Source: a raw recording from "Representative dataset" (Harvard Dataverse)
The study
The authors use single-molecule FRET to follow the distance between the extracellular GAIN domain and the seven-transmembrane domain of the full-length adhesion GPCR ADGRL3. Receptors made in HEK293T cells carry Cy3 and Cy5 at two unnatural amino acids (one per domain), are extracted in detergent and are captured on PEG-coated glass by an anti-GFP antibody. There are no cells in the field.

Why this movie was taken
The collection has one field per condition: wild type or the cancer-associated GAIN mutant S810L/E811Q, each with or without the antibody fragment LK1. This is the mutant without LK1. Green, Cy3 donor; magenta, Cy5 acceptor; white, both. An isolated spot is usually one receptor; not all carry both dyes. Inferred illumination: 0-44.9 s donor laser (more magenta relative to green means higher FRET, dyes closer); 44.9-45.7 s dark; then direct acceptor excitation to 75.6 s, when magenta shows only unbleached Cy5, not FRET. Bleaching or blinking can also change or remove spots. The 211 frames are 0.36 s apart, each averaging 12 raw frames (30 ms assumed), which hides faster changes. Smoothed, background-subtracted central crop, enlarged 2x; fixed contrast, bright spots clip; no bleed-through or bleach correction; scale unknown.

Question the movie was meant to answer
What FRET do individual mutant receptors show without LK1, and does it change over time?

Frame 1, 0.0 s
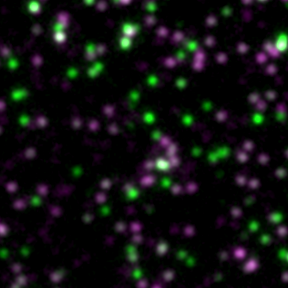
Each spot is probably one full-length ADGRL3 receptor, freed from the cell in detergent and held on the glass by antibody. In ADGRL3, a large extracellular region ends in the GAIN domain, which sits on the seven-transmembrane (7TM) domain that signals to G proteins. In adhesion GPCRs generally, GAIN cleaves itself but stays bound, burying a tethered agonist peptide; the peptide can activate the 7TM if exposed or released. How GAIN is posed over the 7TM may therefore tune signalling. With one dye on each domain, energy transfer from Cy3 to Cy5 reports that pose. The experiment asks which poses the S810L/E811Q mutant adopts without LK1, and whether single receptors switch between them.

At the start the population is mixed. Many receptors emit from both dyes, with Cy5 often dominant under donor excitation, so their GAIN and 7TM labels are close enough for substantial transfer. Their differing ratios suggest several poses, though one frame cannot separate stable differences from exchange averaged within 0.36 s. Other spots show almost only Cy3, either because the domains are far apart or because Cy5 is missing or dark; the later acceptor excitation should help distinguish these. The faintest Cy5 spots may be acceptor-only receptors weakly excited directly, and the brightest, crowded ones probably contain several receptors.

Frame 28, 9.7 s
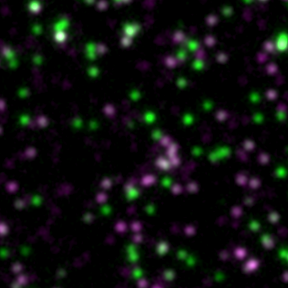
Most mutant receptors hold their donor-acceptor balance over these ten seconds, so the average GAIN-7TM pose usually lasts longer than this. A few change. A receptor in the lower centre shifts toward Cy5 within 1.4 s and stays there; Cy3 falls as Cy5 doubles, so this is a candidate move to a closer pose, although dye photophysics could also explain it. One near the left edge turns more mixed after about 6.5 s, Cy3 rising as Cy5 falls, perhaps opening slightly. A third, right of centre near the top, turns mostly Cy3 at 7.6 s and is back by 8.3 s: a Cy5 blink or brief opening. At the right edge, both dyes brighten together between 4 and 5 s, which a distance change would not do; a second labelled receptor probably lit up or bound. Its Cy5 is lost at 8.6 s, leaving Cy3.

More often, Cy5 emission gives way to Cy3 and does not return in the frames seen, as in the two neighbours left of centre that switch by 5 s. This is probably Cy5 bleaching, which relieves the donor, rather than GAIN separating far from the 7TM. About as many two-dye receptors lose both signals in one step, as when Cy3 fails first, and one Cy3 spot dims by a step. None of this needs release of GAIN.

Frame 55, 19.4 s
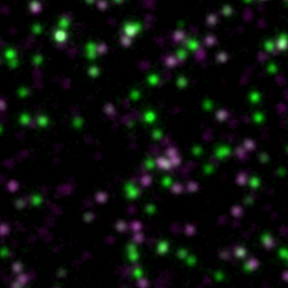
Most mutant receptors still keep one Cy3-Cy5 balance, so their average GAIN-7TM pose holds for ten seconds or more. The commonest change is again one-way: five or more receptors, including one at mid-left by 16.2 s, lose Cy5 emission while Cy3 brightens. An isolated receptor left of centre is Cy3-only from 16.9 s and dark by 18.7 s, as expected when one receptor's acceptor and then donor bleach.

Other changes need sorting by whether Cy3 answers Cy5. In an isolated lower-left receptor, Cy5 drops more than half at about 10 s with no rise in Cy3; energy transfer hardly changed, so its Cy5 probably dimmed or was quenched rather than GAIN opening. In the lower-centre receptor that had gained Cy5, Cy5 halves at 10.4 s as Cy3 rises, a candidate return to a more open pose. A bright lower-right spot also shifts reciprocally by 13.0 s, but could hold two receptors. The upper receptor right of centre repeats its brief Cy3 flip at 10.8 s and recovers by 11.5 s. Toward the right edge, one turns Cy3-only at 12.6 s, then dimly mixed from 13.7 s, suggesting Cy5 blinking.

Donors recover too: a central-cluster receptor dark since 5.0 s regains both dyes at about 10.8 s, and an upper-centre Cy3 receptor returns at its old position by 18.7 s after some 12 s dark.

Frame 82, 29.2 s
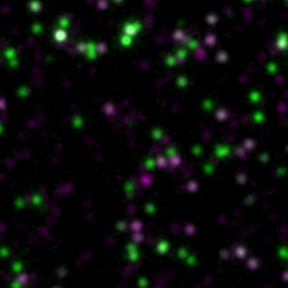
The mutant population is losing fluorescent dyes faster than it visibly changes shape. Receptors that keep both dyes mostly hold their earlier GAIN-7TM balance, now for up to 29 s. At least five lose Cy5 emission while Cy3 takes over, including one below the bright upper-centre cluster by 27.4 s. A receptor left of centre becomes Cy3-only at 20.2 s and dark by 21.6 s, the sequence expected of one molecule. Several Cy3-only receptors vanish, probably by donor bleaching. Two isolated lower-left receptors in a dimly mixed state also end with Cy3 alone, one then going dark. The latter entered that state at 20.2 s by losing more than half its Cy5 emission with no rise in Cy3, so its Cy5 dimmed rather than GAIN opening.

The clearest reversible change is in the central cluster: one receptor turns mostly Cy3 at 24.8-25.6 s and regains its balance by 26.3 s, Cy3 and Cy5 changing in opposite directions. This is a brief opening or a Cy5 blink of about a second. Below that cluster, another receptor loses its Cy3 from 27.7 s while its Cy5 stays almost level; a close pose should have raised Cy5 clearly, so a closer pose is unproven and an overlapping Cy3 receptor may have blinked. At lower right, one receptor's Cy5 halves by 29.2 s with Cy3 flat, again a dimmed Cy5. A new two-dye spot by 23.8 s at upper left is probably a recovered donor or fresh binding.

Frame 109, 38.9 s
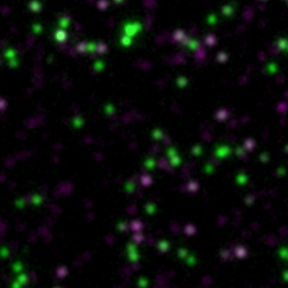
Dye loss still dominates, and one isolated lower-left receptor shows how a changing colour can mislead about GAIN. It is dimly mixed at 29.2 s and Cy5-dominant from 31.0 s, but its Cy3 hardly moves as Cy5 triples. Closer domains would have dimmed Cy3, so its Cy5 probably became brighter by leaving a quenched state. Only at 33.8-34.2 s do the dyes oppose each other: Cy3 doubles, Cy5 falls by about 30%, and both recover by 34.6 s. GAIN may briefly have swung away from the 7TM, but a Cy5 dark interval shorter than one averaged frame, split across two, would look the same.

Below the central cluster, the receptor that had lost its Cy3 regains it at 29.9 s with Cy5 nearly unchanged, so no closer pose is shown. The right-hand receptor whose Cy5 had halved emits Cy3 alone from 29.9 s, its Cy5 dark or bleached. At right near the upper edge, one spot's Cy5 drops sharply at about 36 s while Cy3 stays flat, which points to one acceptor lost among several, not an opening.

Elsewhere, at least six receptors become Cy3-only, probably by Cy5 bleaching. One in the central cluster does so by 31.0 s and is dark by 35.6 s; the one that dipped there earlier loses Cy5 at 35.6 s, to about the same Cy5 level as in its dip. Most surviving two-dye receptors hold their average pose.

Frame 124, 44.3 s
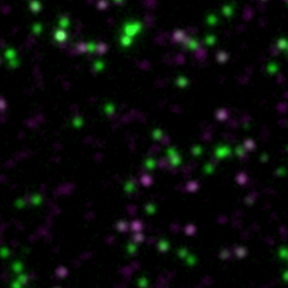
One mutant receptor makes the largest low-to-high FRET change of this interval: at right, below the bright Cy3 cluster, it emits Cy3 alone through 41.8 s, then is Cy5-dominant from 42.1 s to the end. Both dyes return to the levels held before Cy5 was lost at 29.9 s, so the acceptor was not bleached. Either a dark Cy5 recovered after some 12 s, or GAIN moved from far to close to the 7TM; so abrupt a jump from almost no transfer, back to the same levels, makes Cy5 recovery the likelier guess.

A second return follows: the receptor left of the lower-centre pair regains Cy5 at 43.6 s as its Cy3 falls, and stays mixed through 44.3 s. Conversely, an isolated receptor in the right half, midway up, dips to mostly Cy3 at 39.2-39.6 s and is mixed again by 40.7 s: a Cy5 blink or brief opening. The isolated lower-left receptor loses up to 40% of its Cy5 at 40.7-41.8 s without any rise in Cy3, so that dip is the dye, not GAIN.

Dye loss continues. An upper-right receptor becomes Cy3-only by 39.6 s, and a lower-centre Cy3 spot vanishes by 41.8 s. The bright lower-right spot loses about half of both emissions in one step by 43.2 s, supporting two receptors there. Most other two-dye receptors hold their pose.

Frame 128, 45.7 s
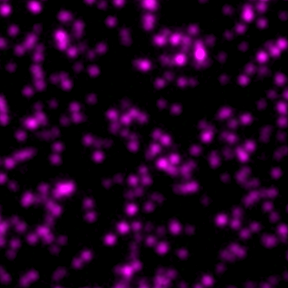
The receptors have not moved or assembled; the laser change now reveals which carry a working Cy5. Both dyes dim together at 44.6 s as donor light ends, so that is not bleaching. Direct excitation at 45.7 s then shows several times more Cy5 spots than donor excitation did. Many bright ones, such as those just right of the upper-centre Cy3 cluster, match faint earlier patches, supporting acceptor-only receptors: their Cy3 is missing, dark or bleached.

Most of the bright upper-centre Cy3 cluster and several isolated Cy3 receptors have no matching Cy5, so their donor-only emission says nothing about GAIN position. Others do match: the isolated, mostly Cy3 receptor in the upper centre sits on a clear Cy5 spot, making it a good candidate for a genuine low-FRET, more open pose. Crowding makes some matches chance overlaps, and a dark Cy5 could have recovered. Most two-dye receptors show Cy5, as expected. The right-hand receptor that jumped to high FRET does too, but this cannot separate Cy5 recovery from domain motion.

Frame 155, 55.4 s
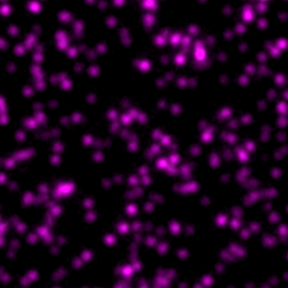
The mutant receptors stay anchored and most keep a working Cy5, but with only the acceptor excited their GAIN-7TM distance can no longer be read. What changes is dye behaviour. About half a dozen receptors dim or go dark against a steady background of neighbours, probably by Cy5 bleaching: the upper one of a close pair left of centre is gone by 52.2 s, and one toward the right, midway up, drops by 48.2 s and stays dim.

Reversible switching is also plain. One upper-right spot falls to about a third of its light at 48.6-50.0 s, is fully bright at 50.4-51.8 s, then is low again from 52.2 s; one at upper left alternates between two levels in the same way, and an isolated spot in the right half flickers from frame to frame. No energy transfer is involved, so this is probably Cy5 blinking, which makes blinking a more credible explanation for the brief Cy3-only dips noted earlier. Levels that leave residual light suggest one blinking Cy5 beside steady ones: overlapping receptors, or, if the two labelling sites take up dyes at random, Cy5 on both domains. Such doubly Cy5-labelled receptors could also explain some acceptor-only spots.

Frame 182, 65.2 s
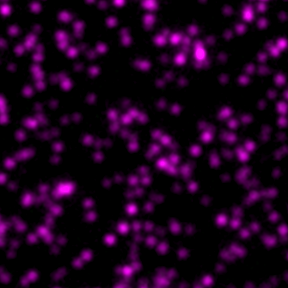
The receptors remain anchored, and only their acceptor dyes change. Several spots fluctuate repeatedly: one just left of a bright receptor in the right half, midway up, is nearly dark at 56.9 s, bright at 61.9 s, dim at 63.4 s and bright again at 65.2 s. Another, toward the upper-right edge, keeps switching between full brightness, as at 56.9 and 63.4 s, and about a third of it; the upper-left switcher also continues. Without donor excitation this cannot be FRET, so Cy5 is probably switching between bright and dark or quenched states; intermediate levels may average faster blinking. This strengthens the caution that brief Cy5 dips under donor light need not mean GAIN moved, although blinking rates may differ between lasers.

Other losses are stepwise. The bright upper-centre spot dims by 61.9 s and stays lower, and an elongated lower-centre spot loses its left part by 58.7 s, leaving a compact one. The Cy5 spot beneath the mostly Cy3 upper-centre receptor, the low-FRET candidate, falls by more than half at 63.4 s and stays there, so more than one Cy5 may lie there and part of the match may be a neighbour. All fit bleaching of one Cy5 among several. Most receptors keep steady Cy5, so stable acceptors remain the norm.

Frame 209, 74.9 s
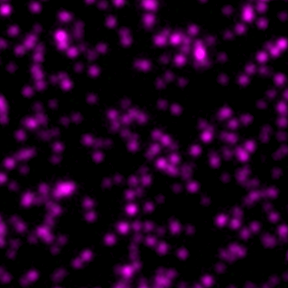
The mutant receptors stay anchored to the end, and most keep a steady Cy5, so the remaining changes again come from the dye, not from GAIN moving. The isolated blinker in the right half, left of its bright neighbour, drops by 67.0 s, is almost dark for about 2 s to 72.0 s, partly returns at 73.4 s and is bright at 74.9 s. Its repeated recovery confirms reversible Cy5 dark or quenched states, some lasting seconds.

The other two switchers settle. The upper-left spot, which had alternated between two levels, stays in its brighter one from 65.5 s, so this gain is its Cy5 recovering again rather than fresh binding. The upper-right one holds a level between its former two from 66.6 s, as a partly quenched dye could. Losses look like bleaching: one spot at the right of the central cluster dims by 69.8 s and stays low.

Overall, these receptors showed mixed FRET levels, mostly stable until a dye failed. The few reversible changes in which Cy3 and Cy5 moved in opposite directions remain candidates for GAIN motion, because Cy5 blinking can produce similar dips; those in which Cy5 changed alone point to the dye.

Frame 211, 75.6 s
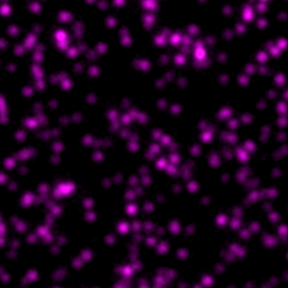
The receptors stay anchored through these last 0.7 s, and nearly all keep the same Cy5 emission. The known blinker in the right half, below and left of its bright neighbour, drops to roughly half its light between 74.9 and 75.2 s and stays there to the end. It is still visible, so its Cy5 is probably spending part of each 0.36 s average in a dark state, or is partly quenched. A second receptor, left of the lower-centre bright spot, dims at the same step and also keeps some light. It could have lost one of two Cy5 dyes or entered a dimmer state, and the movie ends too soon to tell.

Neither change reports GAIN moving, because Cy3 is not being excited. Both show that Cy5 can change faster than one frame, so an abrupt Cy5 drop under donor light is not by itself evidence of domain opening.

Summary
ADGRL3's GAIN domain sits on the 7TM domain that signals to G proteins. With one dye on each, Cy3-to-Cy5 transfer reports their distance. At 0 s, the captured S810L/E811Q receptors, without LK1, ranged from Cy3-rich to Cy5-rich. Two-dye receptors that kept both dyes mostly kept their balance, about a dozen of them for the full 44 s. The commonest change, through 44.3 s, was loss of Cy5 emission while Cy3 persisted or brightened, sometimes followed by darkness, as expected when acceptor and then donor bleach.

A few receptors changed reversibly, Cy3 and Cy5 moving in opposite directions: brief flips toward Cy3 at 7.6 and 10.8 s, 24.8-25.6 s, 33.8-34.2 s and 39.2-39.6 s. One at right became Cy3-only at 29.9 s, then regained its earlier Cy5-dominant balance at 42.1 s. In other receptors Cy5 dimmed or brightened while Cy3 stayed flat, which points to the dye, not the domains. Direct excitation from 45.7 s revealed many acceptor-only spots and left most Cy3-only receptors without a matching Cy5. Through 75.6 s the receptors stayed anchored, most with steady Cy5, while some bleached and a few switched repeatedly.

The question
The movie answers this partly. Individual mutant receptors show different FRET levels: many have intermediate to high transfer, and at least one is a low-FRET candidate (0.0 to 44.3 s, with Cy5 at its position from 45.7 s, although a step at 63.4 s suggests more than one Cy5 there). Most hold their level until a dye fails, so exchange between average poses is usually slower than tens of seconds, or faster than 0.36 s and averaged out. Reversible changes are few and mostly last about a second or less; they are candidates for GAIN motion, but Cy5 blinking without donor excitation at 45.7-75.6 s offers another explanation, and similar acceptor blinking occurs in the wild-type movie, so it is not peculiar to the mutant. Without corrected intensities, the movie gives neither FRET values nor an effect of mutation or LK1.

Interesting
1. Individual receptors seem to remember their pose. The upper-centre receptor stays mostly Cy3 to 44.3 s, while others stay Cy5-rich, each at its own level. This could mean long-lived GAIN poses, but different dye environments or label placement could do the same. Moderate confidence. Test with corrected, alternating-laser FRET, swapped dye sites and anisotropy.

2. The strongest Cy5 blinker, right of centre, nearly coincides with a steady Cy3-only receptor. If both dyes are on one molecule, its GAIN may lie far from the 7TM; but Cy3-only receptors match Cy5 spots little more often than chance, and a slight offset makes chance overlap plausible. Low confidence. Test with dual-colour registration and alternating excitation, looking for Cy3 responses as Cy5 blinks.

3. Several acceptor-only spots outshine Cy5 on two-dye receptors, and some dim to partial light or switch between two levels (upper right and upper left, 45.7-65.5 s). They may carry two Cy5 dyes, or be receptor pairs. Low to moderate confidence, since illumination may vary. Count bleaching steps in single-site and double-site receptors, at lower density.

